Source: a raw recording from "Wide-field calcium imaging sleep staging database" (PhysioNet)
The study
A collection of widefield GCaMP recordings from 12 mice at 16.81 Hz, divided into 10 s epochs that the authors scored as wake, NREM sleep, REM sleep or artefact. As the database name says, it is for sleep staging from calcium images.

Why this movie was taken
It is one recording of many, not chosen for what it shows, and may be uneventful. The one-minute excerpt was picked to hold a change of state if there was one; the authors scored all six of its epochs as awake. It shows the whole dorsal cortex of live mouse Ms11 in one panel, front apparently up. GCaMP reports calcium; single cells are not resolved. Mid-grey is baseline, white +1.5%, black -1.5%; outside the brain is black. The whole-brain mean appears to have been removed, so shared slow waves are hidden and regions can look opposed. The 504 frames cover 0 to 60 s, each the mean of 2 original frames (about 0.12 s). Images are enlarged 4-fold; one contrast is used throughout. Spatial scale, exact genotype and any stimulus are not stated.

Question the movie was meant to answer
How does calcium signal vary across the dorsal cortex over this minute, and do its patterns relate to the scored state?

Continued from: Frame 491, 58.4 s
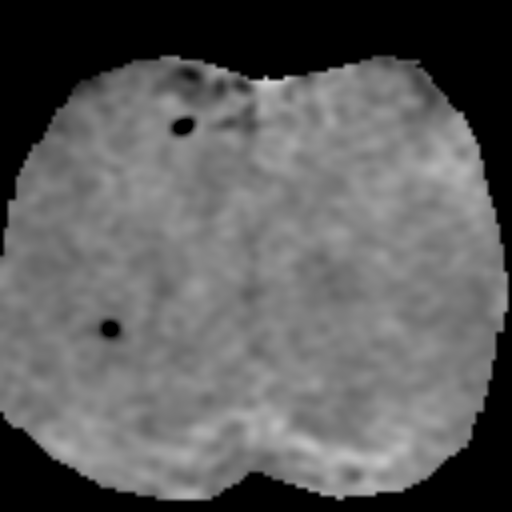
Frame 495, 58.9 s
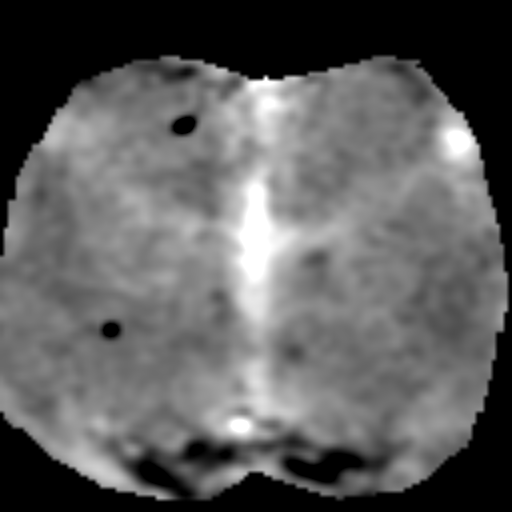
The mouse probably makes another forceful movement, again shifting the brain or its venous blood. The rear margin brightens first, at 58.6 s. By 58.7 s the sagittal sinus region exceeds +1.5% within one distinct frame, with the familiar side branch and a larger rear patch. The rear margins flip by 58.9 s to hard-edged deficits below -1.5% on both sides while the midline stays high, a reversal too fast for GCaMP to release calcium.

Both anterolateral edges brighten, the stronger from 58.7 s and its partner by 58.8 s, and hold as the rear flips. This resembles 17.9 and 24.5 s rather than the initial darkening at 52.0 s, so orofacial sensorimotor firing with movement remains plausible, though edge displacement could add to it.

Faint bands reach laterally from the midline in both hemispheres; sensorimotor firing is possible, but tributary veins are as likely. Lateral cortex dips as the rear rises and partly recovers as it darkens, suiting mean subtraction. Movement would fit wakefulness.

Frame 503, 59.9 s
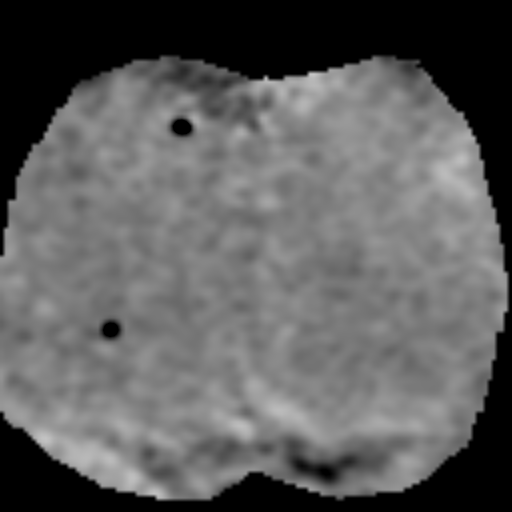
The cortex settles within a second of the probable movement, this time without the second swing seen at 52.5 s. The sagittal sinus region loses most of its excess between 58.9 and 59.2 s, then fades more slowly to near baseline by 59.9 s. Fast GCaMP6f lines can halve their signal in about 0.14 s (PMC4177405), so this decline alone does not exclude medial motor firing; the vein-like shape and the simultaneous rear reversal still favour blood or tissue shift. The rear deficit deepens until 59.2 s over one hemisphere and then clears abruptly by 59.4 s, but persists more weakly over the other, so the rear veins recover unequally.

The weaker anterolateral edge fades by 59.3 s, while the stronger declines over about half a second to a faint, broader rise. That pace suits calcium leaving GCaMP as orofacial firing subsides, though edge tissue relaxing would look similar. A patchy dip returns at the medial frontal edge at 59.4 s, probably residual displacement.

Little regional activity remains. Over the minute, repeated probable movements dominate the strongest changes; they fit the wake score, but no state transition is evident.

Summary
Neurons across the dorsal cortex of mouse Ms11 admit calcium when they spike, and GCaMP reports their pooled activity relative to the brain average. Thalamic, local and callosal circuits couple the areas, while blood volume and brain movement also alter the light. The cortex lay near baseline between disturbances. Abrupt events at 7.0–7.4, 17.7–17.9, 24.3–24.8, 36.4–37.3, 48.8–49.2, 51.9–53.1 and 58.6–59.4 s, with weaker ones near 0.7, 4.7, 23.1 and 43.2 s, struck the rear margin, often with the sagittal midline. The rear reversed sign within about 0.1–0.3 s, too fast for GCaMP, so movement of brain or venous blood is likelier than firing. The frontolateral edges swelled slowly without a jolt near 21, 30.5 and 45 s, and held through or outlasted jolts at 7.5–9, 24.8 and 48.5–49.3 s; sensorimotor firing is plausible there, although edge displacement contributes. Weak, broad contrasts are better candidates for regional activity: a paired medial parietal rise at 48.8–51.8 s, probably hindlimb or trunk cortex, and visual–retrosplenial dips after 36.7 and 52.4 s.

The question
The movie answers the question partly. It shows how the relative signal varies: strong, fast changes concentrate at the midline, rear margin and frontolateral edges (17.7, 24.5, 52.0 and 58.9 s), while most of the cortex varies weakly and slowly (49–51.8 s). The strongest changes probably mix movement and blood with calcium. It cannot itself show whether patterns track state, because all six epochs were scored awake and I saw no transition. Three other recordings of this mouse help: rear jolts of similar size occurred in five of eleven wake epochs and in none of four NREM and three REM epochs. Jolts therefore fit wakefulness, but their absence does not mean sleep, and they probably report movement rather than cortical state; behaviour was not shown. Quiet intervals such as 33.9 s could not be told from sleep. Mean subtraction would hide a slow wave shared by all areas.

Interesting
The frontolateral edges brighten with jolts (0.5–1.0, 48.5–49.3 s), often starting just before the rear moves, and also without them (21, 30.5 s). In another recording of this mouse, both edges rose by 0.6–0.9% for two seconds during scored NREM sleep with no rear jolt. Mechanical displacement alone is therefore a poor explanation, and so is orofacial movement alone. Confidence in neuronal firing is moderate. Their later lows resemble those before the rises, so they are weak evidence for delayed blood absorption. Face video and reflectance correction would test it.

The sagittal midline repeatedly brightens with the same side branch and rear patch (6.9, 24.5, 52.0, 58.7 s). It stays below baseline from about 25 to 51.5 s and above it afterwards, each change starting with a jolt. Movement could shift blood or tissue around a fixed venous tree. I am fairly confident that vessels are involved, but not in the mechanism. A vessel map, accelerometer and calcium-insensitive fluorophore would help.

Medial parietal cortex rises on both sides within about 0.1 s at 48.8 s and lasts three seconds; a similar pair accompanies a jolt in another wake recording of this mouse. In other work, hindpaw regions become active with locomotion (PMC10592480). Confidence in a limb or trunk response is moderate. The visual–retrosplenial dips after some jolts are less secure, since lower firing or blood absorption could produce them. Many events should be aligned to measured movement, using corrected signals without mean subtraction.

